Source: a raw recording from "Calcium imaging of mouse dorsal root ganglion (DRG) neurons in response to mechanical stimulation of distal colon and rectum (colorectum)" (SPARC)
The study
Mouse colorectum, spinal nerves and attached DRGs are kept alive ex vivo in 32–34°C Krebs solution. The colorectum is stimulated by distension, mucosal shear and chemicals, to characterise the mechano- and chemosensitivity of colorectal afferents and locate them in the ganglia.

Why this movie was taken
It is one of many recordings, across mice, ganglia and stimuli. It shows the L6 DRG of mouse 20200130 (female, 15.7 weeks, saline group). The stimulus, read from the file name, is probably graded colorectal distension (steps from 15 to 60 mmHg); onset times are not recorded. VGLUT2 sensory neurons express GCaMP6f (brighter when calcium rises); only a small share of a ganglion's neurons serve the colon. Widefield. Top: fluorescence as deposited, reduced in size. Bottom: same field, aligned, each spot's rise over baseline relative to its surroundings (black none, white 4%), lightly smoothed. It hides field-wide changes; movement, focus shifts or debris can light it up, and rings or crescents are probably dust. 175 frames, 0 to about 35 s (timed from this mouse's other recordings), one in 12 of 2100 kept, so brief events can be missed. Scale not recorded.

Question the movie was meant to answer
Do any neurons in this ganglion change calcium during the recording and, if so, which, when and for how long?

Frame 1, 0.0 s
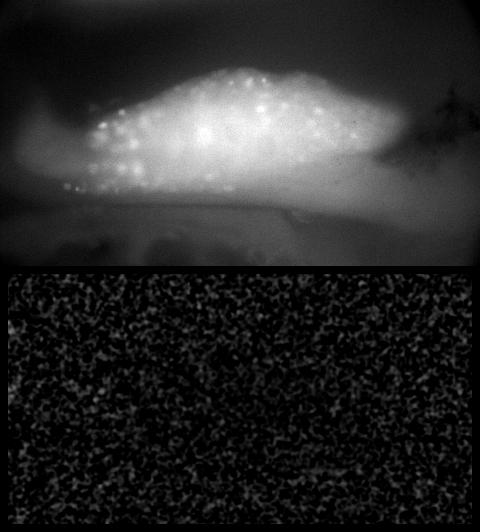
The L6 ganglion houses the cell bodies of sensory neurons, whose single axon splits into a branch to the periphery and one to the spinal cord. A minority should innervate the colorectum. When stretch opens mechanosensitive channels in their endings, spikes travel centrally and can also invade the soma, where voltage-gated channels admit calcium that GCaMP6f reports. Graded distension, the probable stimulus, would sort these afferents by threshold: some fire at mild filling, others only at noxious pressures, and most of the ganglion, serving skin, muscle or other viscera, should stay silent.

At this moment the ganglion looks largely at rest. Bright somata stand out at one tapered end and along the margins, while the centre glows diffusely, probably from out-of-focus neurons stacked in depth. Standing brightness reflects GCaMP expression, focal depth and resting calcium together, so a bright cell is not necessarily an active one, and some could be stressed by dissection. The relative-change map is mostly noise. Two faint adjacent spots coincide with bright somata at the tapered end; they could be slightly raised calcium, but they barely exceed the noise and a small tissue shift at a bright cell's edge would look similar. No neuron is clearly responding yet.

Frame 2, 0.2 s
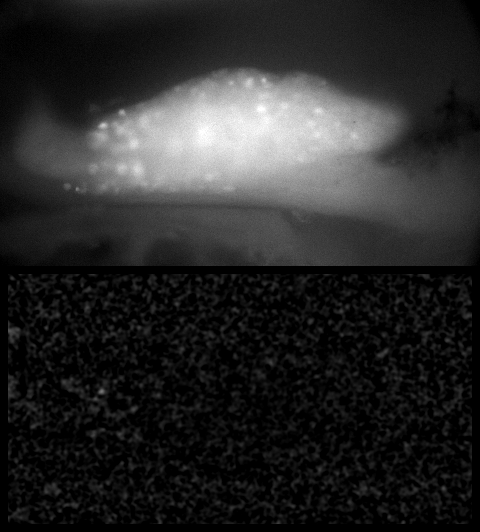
The ganglion still looks at rest over these 0.2 s, with no neuron making a clear calcium rise. Of the two faint spots noted earlier, the one over the brightest soma on the upper margin of the tapered end persists at about the same weak level, while its neighbour has sunk almost into the background. The map's noise has also dropped everywhere, so the remaining spot stands out more without the cell having become more active.

A soma whose calcium had just risen with a burst of spikes could stay bright this long, because GCaMP6f typically takes a few tenths of a second or more to fade after calcium falls. The persistent spot could therefore be a small residual or ongoing calcium elevation in that one neuron. A slight shift of such a bright, sharp-edged cell would look the same, and nothing yet links it to colorectal stretch.

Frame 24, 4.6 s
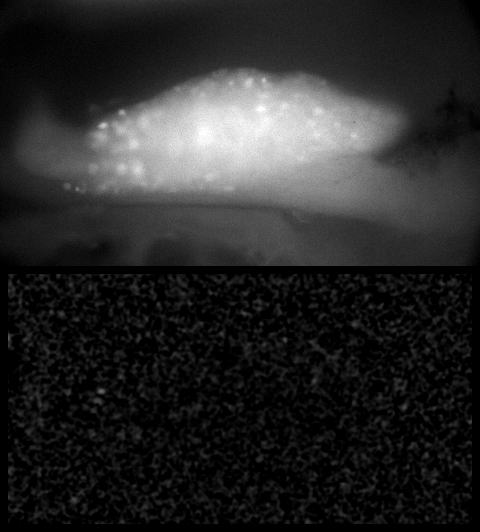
The ganglion stays at rest over these 4.4 s, and no neuron makes a distinct calcium rise. The bright soma on the upper margin of the tapered end holds a steady signal of about 1.1%, varying much less than it stands above the noise. Six or seven other bright somata at that end share weaker steady signals of roughly 0.5–0.7%.

This duration argues against my earlier idea of a residual transient: calcium left from one burst should have decayed well within 4 s, with GCaMP6f dimming soon after. Steadily raised resting calcium or tonic firing could hold the signal up in one cell. That so many neighbouring bright, sharp-edged somata share it, all without an onset, makes a small difference in tissue position or focus at that end likelier than firing. If distension has begun, it has not visibly recruited any soma here; it may equally not have started.

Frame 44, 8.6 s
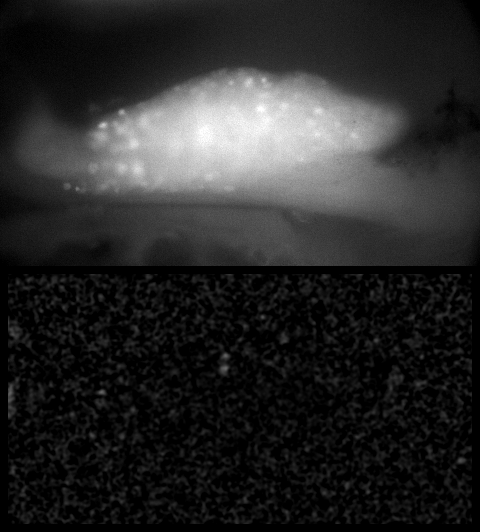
Two neighbouring spots in the ganglion, just beneath the middle of its upper margin, have brightened and are probably the first real calcium rises here. They do not start together. The deeper one is weakly raised from about 5.5 s, at 0.4–0.7%, and climbs to about 1.2% by 8.6 s; the one nearer the margin is silent until 8.0 s and then reaches about 1% within half a second. No sharp bright soma lies there in the raw image, so a small tissue shift explains this less easily than it does the tapered-end signal.

Different onsets suggest two neurons rather than parts of one, dim or out of focus, each invaded by spikes that open voltage-gated calcium channels. Haze from surrounding cells would dilute the relative rise, so the true change could be larger. The whole ganglion shifts slightly from about 7.2 s, perhaps a pull from the first distension step. If so, the marginal cell started about 1 s after it, but the deeper one was already active before it.

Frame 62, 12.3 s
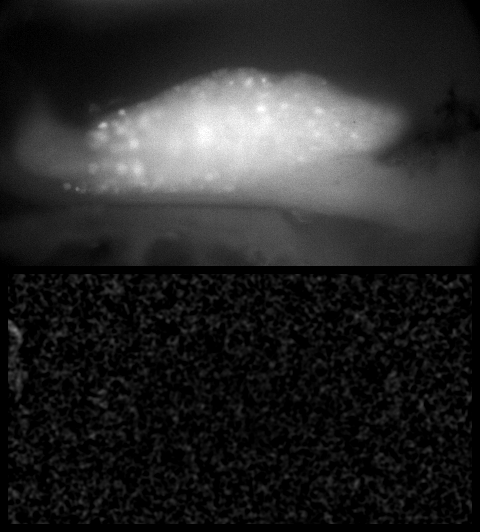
Two adjacent neurons beneath the middle of the upper margin have completed a short-lived calcium rise. Both peak near 9.5 s at almost 2% and then fade in place. The marginal cell is largely gone by 11 s, while the deeper one keeps about 0.8% until 11.3 s and reaches the noise by about 12 s. Fixed position and fading in place favour neurons over drifting debris.

A single spike's GCaMP6f signal would usually fade sooner than this, so each cell probably fired a short train until pumps and mitochondria cleared the calcium. The deeper cell rose almost 3 s earlier and fell later, which one blurred soma seen as two parts would not explain. Both signals decline while the ganglion is still slightly displaced; it settles back only at about 12.2 s, some 5 s after it moved. A stretch step that recruited the marginal cell and let it adapt would look like this, but spontaneous firing is not excluded. The tapered-end somata keep their steady, slowly weakening signals, and no other neuron visibly joins in.

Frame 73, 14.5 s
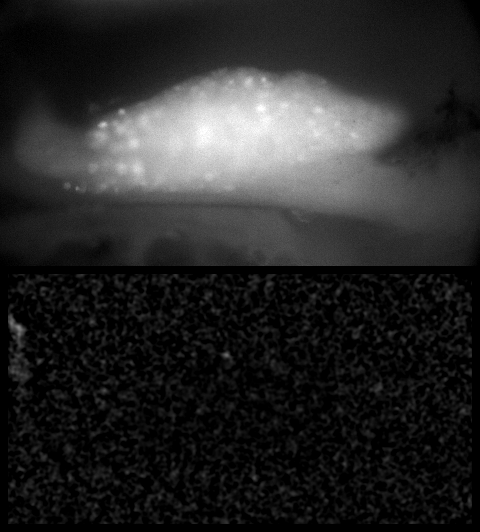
Two neurons may be starting calcium rises together. A small spot appears by 14.5 s at the site of the more marginal of the earlier pair, at about 1.2%, while its deeper neighbour stays dark, which supports two separate cells. At the same moment a weaker signal, about 0.8%, appears at the end of the ganglion opposite the tapered one, where nothing was visible before 14.1 s.

Both begin within about half a second of a renewed displacement of the whole ganglion, from about 14.0 s, that is larger than the one between 7.2 and 12.2 s. In published work with this preparation, distension was given as 5 s steps of 15, 30, 45 and 60 mmHg (PMC6513768). A second, stronger step that pulls on the tissue and recruits a higher-threshold afferent would fit, though the pull alone could also light up a cell. The growing patch beyond the tapered end lies in soma-poor tissue and is movement. The bright tapered-end soma weakens further, which adds no evidence of firing.

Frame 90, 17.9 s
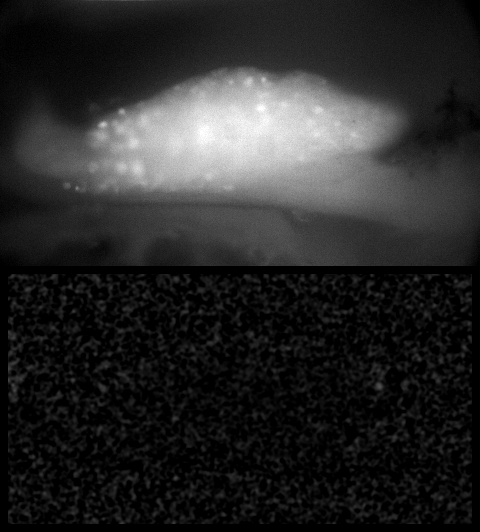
A second neuron has probably become active at the end of the ganglion opposite the tapered one, and it keeps firing. Its calcium signal reaches about 1.3% by 15.1 s and holds in place at 1.0–1.7% through 17.9 s. Calcium from one burst would be fading by then, so the cell is probably firing repeatedly, as a slowly adapting stretch afferent could.

The neuron beneath the middle of the upper margin fires differently. Its rise at 14.5 s was a real, brief transient, peaking near 1.4% at 14.7 s and gone by 15.3 s. A stronger one peaks at about 2% near 16.3 s and fades by 17.9 s. Two short bursts suggest intermittent firing.

Both cells started just after the ganglion was displaced at about 14 s, and it is still displaced at 17.9 s. A sustained distension step could drive both, one tonically and one in bursts. Their different time courses argue against one shared artefact, although the steadier signal parallels the displacement and could owe something to focus.

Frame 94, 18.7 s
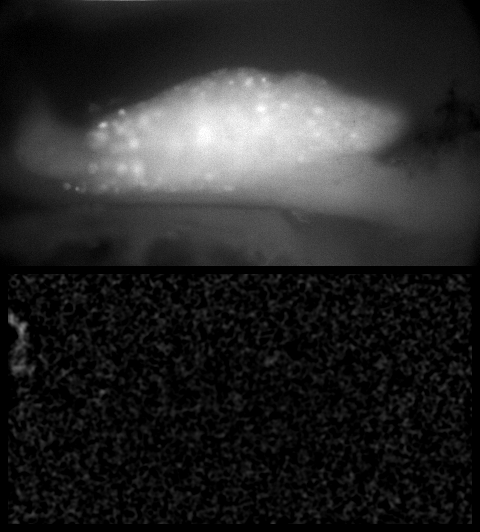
The neuron at the end opposite the tapered one has probably stopped firing. Its calcium signal holds at about 1.1% through 18.3 s, is still 0.9% at 18.5 s and falls to 0.4% by 18.7 s. A fall within a few tenths of a second fits GCaMP6f dimming once spikes cease and calcium is cleared.

The whole ganglion springs back at about 18.5 s, after being displaced since about 14.0 s. The neuron was active for about 4 s, almost exactly as long as the displacement, so a slowly adapting afferent answering a distension step until its release fits well. Movement remains the main rival, because a cell brought into focus by the pull would also go dark on release. The patch beyond the tapered end grows from 18.3 s along the blurred edge of soma-poor tissue as it moves.

The neuron beneath the middle of the upper margin is silent. The bright tapered-end soma, which had dimmed during the displacement, recovers partly as the tissue returns, supporting position rather than spiking as its cause.

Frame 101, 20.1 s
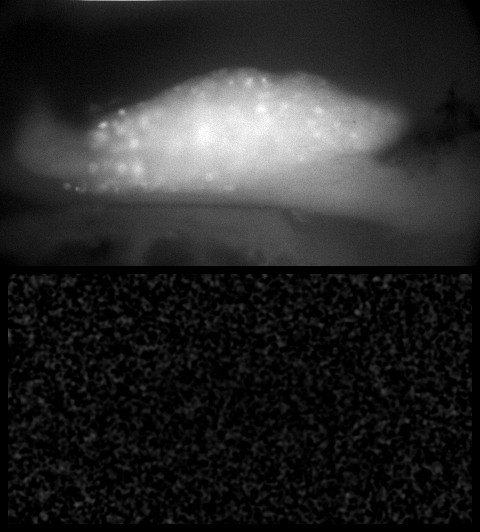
The ganglion's neurons are quiet over these 1.4 s. The cell beneath the middle of the upper margin shows no calcium rise. The end opposite the tapered one falls to the noise by 18.9 s and shows only weak mottling, at most about 0.6%, from 19.7 s.

The tissue is settling after being released at about 18.5 s. The patch beyond the tapered end holds its edge-like shape through 19.3 s, is mostly gone by 19.7 s and nearly absent by 20.1 s, so it marks the return movement rather than a fresh pull.

Quiet between displacements is what distension-driven afferents should show once the gut is emptied, with pumps clearing the last calcium. It does not separate firing from movement for the opposite-end neuron, because both ended together. The bright tapered-end soma has also sunk nearly into the noise, without any onset that would mark spiking.

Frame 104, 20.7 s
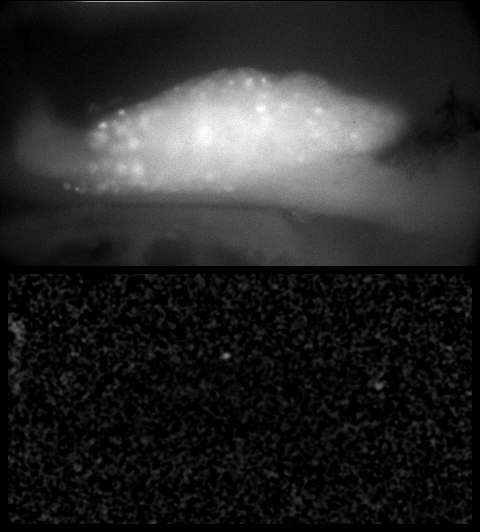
Both probably active neurons may be starting a new calcium rise. At the end opposite the tapered one, the signal is barely visible by 20.3 s, 0.9% at 20.5 s and 1.2% by 20.7 s, at the site of the earlier 4 s episode, which suggests that the same neuron is firing again. The cell beneath the middle of the upper margin jumps to about 1.5% at 20.7 s. Such an abrupt rise suits spikes invading a soma and opening its calcium channels, but one frame cannot establish another burst.

The ganglion is displaced again at about 20.4 s, 6 to 7 s after the displacements at 7.2 and 14.0 s. This regular spacing suggests a third distension step, pulling on the tissue and exciting afferents at once. A slight focus shift could still light up a site, and signals that change while the tissue stays displaced would favour firing. No wider group of neurons joins in.

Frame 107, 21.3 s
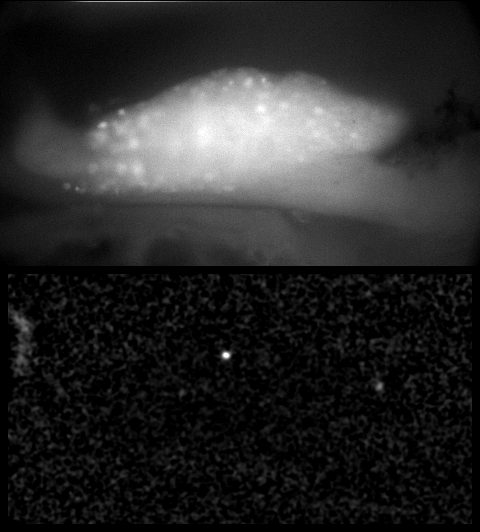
The neuron beneath the middle of the upper margin is now in the strongest calcium rise so far, almost certainly driven by spikes. Its signal climbs from 1.5% at 20.7 s to near the map's 4% ceiling by 21.1 s and holds at 21.3 s; the raw fluorescence, which has no such ceiling, rises 7–9% relative to adjacent tissue. A rise within about 0.4 s suits a rapid spike train opening voltage-gated channels faster than pumps can clear the calcium. The deeper member of the earlier pair stays dark, so the two are almost certainly separate neurons.

The ganglion is displaced over the same interval, but the sharp, bright somata that movement should affect most stay dark in the map. This largely answers my worry that a focus shift lit this site. A distension step could cause both the pull and the firing.

The neuron at the opposite end holds about 1.5%, probably still firing.

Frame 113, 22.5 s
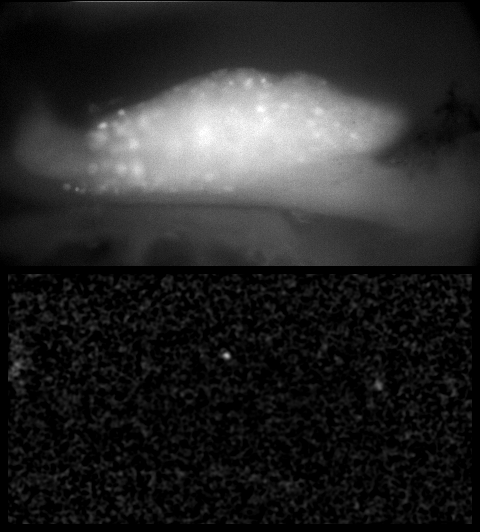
The neuron beneath the middle of the upper margin is now clearing its calcium, so its firing has slowed or paused. Its signal stays near the map's ceiling through 21.9 s, drops to 3% by 22.1 s and to about 2.2% by 22.5 s, without moving. The raw fluorescence confirms that it had hardly fallen before 22 s. A rise within about 0.4 s followed by a slower, smooth fall is what a short spike train would produce, as pumps and mitochondria remove calcium and GCaMP6f releases it.

The neuron at the opposite end behaves differently, holding 1.4–1.8% throughout, which suggests continued firing. The patch beyond the tapered end waxes and wanes, but the ganglion as a whole stays displaced through 22.5 s. The stronger cell therefore declines while the probable stretch continues, by adaptation or a pause between bursts, and movement does not explain the fall. No other neuron joins in.

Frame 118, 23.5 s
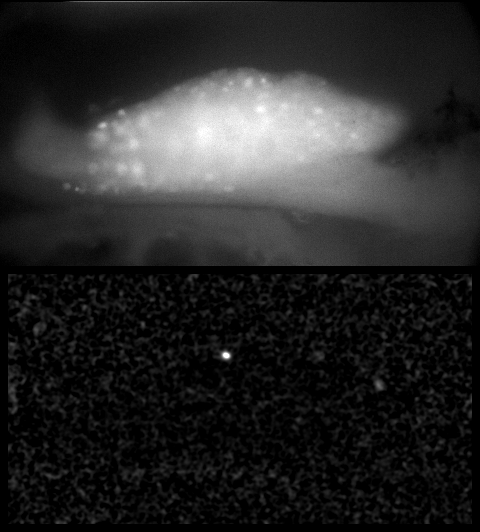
The neuron beneath the middle of the upper margin has fired again before clearing its calcium, so the fall at 22.5 s was only a brief lull. Its signal turns up by 22.7 s, jumps by 22.9 s and sits at the map's ceiling from 23.1 to 23.5 s, with the raw fluorescence about 10% up. Such a fast re-rise in the same compact spot suits a new spike train adding calcium to what pumps had not yet removed. Like the paired transients at 14.7 and 16.3 s, this is repeated bursting during one displacement of the ganglion.

The ganglion stays steadily displaced while this signal dips and recovers, which strengthens the case for calcium over movement: a constant stretch may be driving a cell that fires in bursts. The neuron at the opposite end holds about 1.4%, now for about 3 s, consistent with continued firing. Between them, a faint patch at 23.3–23.5 s barely exceeds the noise.

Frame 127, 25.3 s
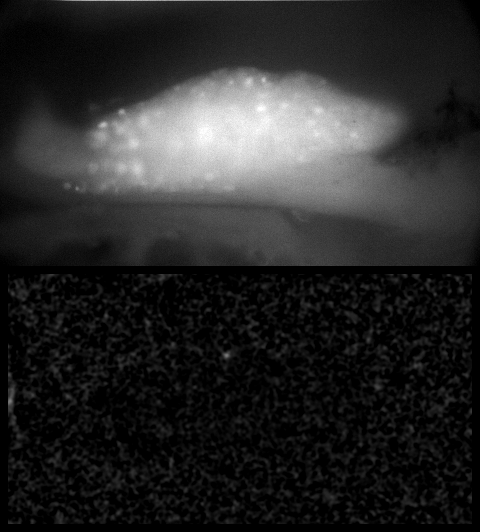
The neuron beneath the middle of the upper margin is clearing its calcium, its firing probably stopped or much reduced. Its signal stays near the map's ceiling through about 24.1 s, then declines steadily in place to 1.4% by 25.3 s, with a time constant of about 1.2 s. A smooth fall, this time without a new jump, fits pumps and mitochondria removing calcium, with GCaMP6f dimming behind them. Counting the brief lull, this episode lasted over 4 s, longer than its earlier ones.

The ganglion springs back at about 25.1 s, after roughly 4.7 s of displacement, as it did at 18.5 s. The stronger neuron began to fade about 0.8 s before this, so it was probably adapting before the stretch was released. The neuron at the opposite end holds 1.1–1.3% until 25.1 s and is down to 0.7% by 25.3 s, so its fall follows the release. This fits a slowly adapting afferent losing its drive, although slight defocus could contribute for this weaker cell.

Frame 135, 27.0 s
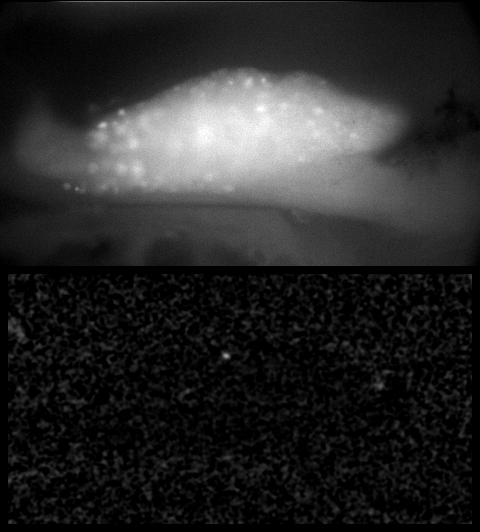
The neuron beneath the middle of the upper margin cleared most of its calcium and has probably begun firing again. Its signal fades in place to about 0.6% at 26.1–26.6 s, low but not fully back to baseline, and reaches 1.8% by 27.0 s. Some calcium, or a few late spikes, remained when the new rise began.

The neuron at the opposite end had fallen to the noise by 26.1 s and now returns, at about 1.1% by 27.0 s. The ganglion is displaced again at about 26.8 s.

The displacements begin near 7.2, 14.0, 20.4 and 26.8 s and the first three lasted about 5 s. Another probable distension recording of this ganglion shows the same pattern, and published steps are four of 5 s at 15–60 mmHg (PMC6513768). Stepwise distension is therefore a better explanation of the shared rhythm than gut contraction, which that protocol suppresses with nifedipine. On this reading the marginal cell has fired in every step and the opposite-end cell from the second onward.

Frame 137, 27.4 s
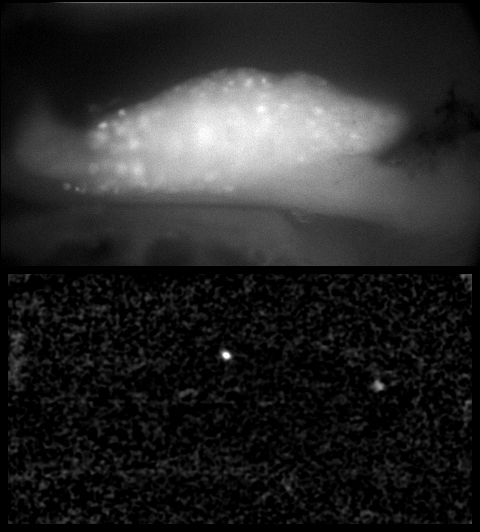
The neuron beneath the middle of the upper margin is in another strong burst, confirming the firing that seemed to begin at 27.0 s. Its calcium signal climbs from about 1.8% to nearly the map's 4% ceiling by 27.4 s, while the raw fluorescence reaches about 10% relative to adjacent tissue. Repeating the speed of the 21 s rise at the same compact spot, it fits a fresh spike train opening calcium channels in one soma.

The neuron at the opposite end also strengthens at each step, from 1.1% to 2.2%, already above its earlier peaks, which makes renewed and stronger firing likelier than noise. The two cells have now risen together three times, near 14.3, 20.5 and 26.8 s, each time just after the ganglion was displaced. This supports a shared drive, most simply a step of distension. The sharp tapered-end somata show no rise, so movement explains the stronger cell poorly, while slight defocus could still contribute to the weaker one. No other neuron clearly joins in.

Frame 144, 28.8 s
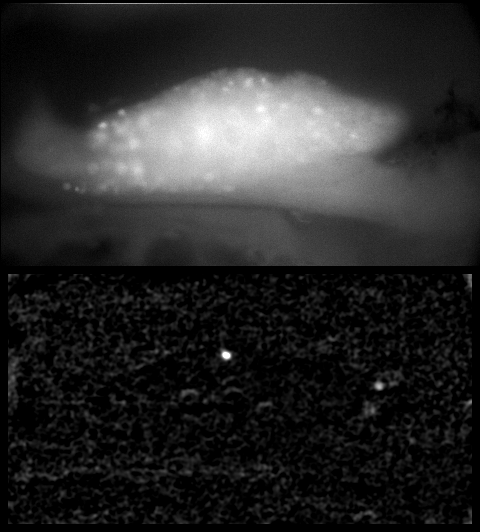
The neuron beneath the middle of the upper margin is firing strongly. Its calcium signal stays at the map's ceiling from 27.4 to 28.8 s, and the raw fluorescence keeps climbing beneath that ceiling, from about 10% to almost 13% by 28.6 s, without the lull that split the 21 s episode. New spikes are admitting calcium at least as fast as pumps clear it.

The neuron at the opposite end holds about 2.5%, its highest level, consistent with stronger firing. A few cell-widths from it, toward the ganglion's lower margin, a fainter blurred patch emerges at 28.4–28.6 s, at about 1.1–1.3%. It is probably another, out-of-focus neuron being recruited: in a recording of this same ganglion plane during mucosal shear, the same spot brightens to about 2% for some 4 s.

Central crescents, probably dust, have strengthened, so the ganglion is still displaced, and a weaker ring-like patch closer to the opposite-end neuron could be movement. The patch beyond the tapered end fades by 28.8 s while the neurons stay active.

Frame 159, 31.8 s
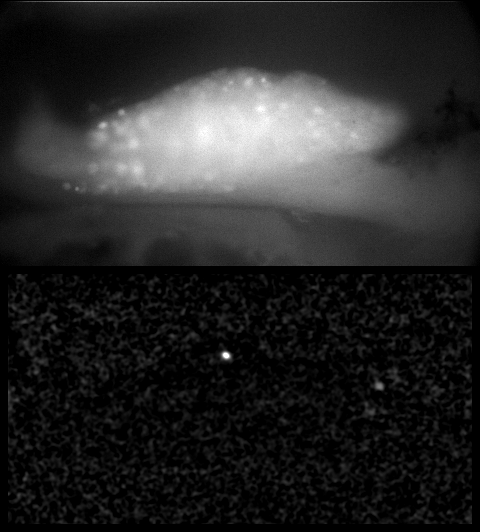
The neuron beneath the middle of the upper margin is in its longest strong episode, still firing. Its signal stays at or close to the map's ceiling throughout these 3 s. The raw fluorescence settles from its peak near 28.6 s to about a fifth lower and holds there until about 31.6 s. GCaMP6f loaded by one short burst should have faded by now, so spikes are still replenishing calcium as pumps remove it, with only mild adaptation. This sustained phase suits a prolonged, strong stretch.

The neuron at the opposite end stays active at about 2–2.5% and is slightly weaker, 1.8%, by 31.8 s, perhaps firing less. The fainter patch toward the lower margin lasts at above 1% through 30.6 s, dips near 31.0 s and is still about 0.8% at 31.8 s, so a further recruited neuron is probable.

At 31.8 s the dust crescents vanish, implying that the image is shifting back into register, yet all three signals remain. This strengthens the calcium reading, especially for the weaker cells.

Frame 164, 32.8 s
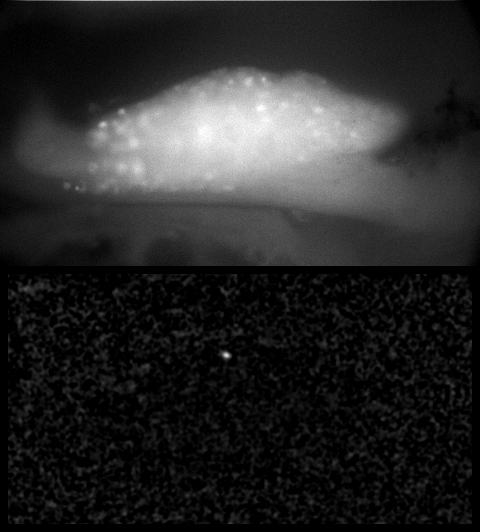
The neuron beneath the middle of the upper margin is coming out of its long burst. Its calcium signal is 3.7% at 32.0 s and dims in place to about 2.5% by 32.8 s. The gradual decline suggests that spikes have slowed or stopped and pumps are now outpacing calcium entry, although the 23 s re-rise shows that such a fall can be only a lull.

The neuron at the opposite end fades over the same interval, from 1.5% at 32.0 s through 0.7% at 32.4 s to the noise by 32.8 s. Having loaded less calcium, it reaches the noise sooner even if both cells stopped firing together. The probable further neuron toward the lower margin is gone by about 32.2 s.

The ganglion springs back between about 31.8 and 32.8 s, as it did at 12.2, 18.5 and 25.1 s. All three signals falling around this return fits withdrawal of a distension step, about 5 s after it began. Focus change could contribute for the two weaker sites, but not plausibly for the strong one's smooth decay.

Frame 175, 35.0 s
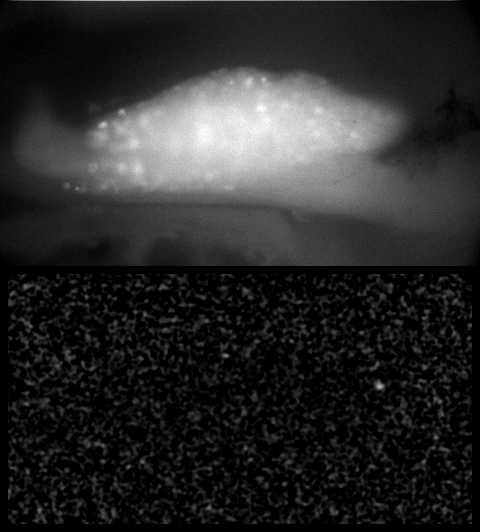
The neuron beneath the middle of the upper margin is still clearing the calcium from its long burst. Its signal falls in place from about 2.5% to 1.2% at 35.0 s, with a time constant of roughly 2.5 s, twice that near 25 s. Scattered late spikes could slow it, or mitochondria, which contribute to recovery after large calcium loads in DRG neurons (PMC6709205).

Meanwhile the neuron at the opposite end has probably resumed firing: about 1% at 33.2 s builds to 1.6% by 34.8 s and about 2% in the noisier last frame, at its earlier site. One cell rising while the other falls argues against a common focus shift. It comes after the probable last distension step has been released, so it could be after-discharge or spontaneous firing.

As the recording ends, one neuron has convincingly burst in all four displacements of the ganglion since 8.2 s, and a second has probably fired in the last three. A deeper neighbour of the first was active only between about 5.5 and 12 s, and a fourth cell was probably recruited only in the last. The timing suggests graded distension, but without a pressure record none can be called a colorectal afferent with certainty.

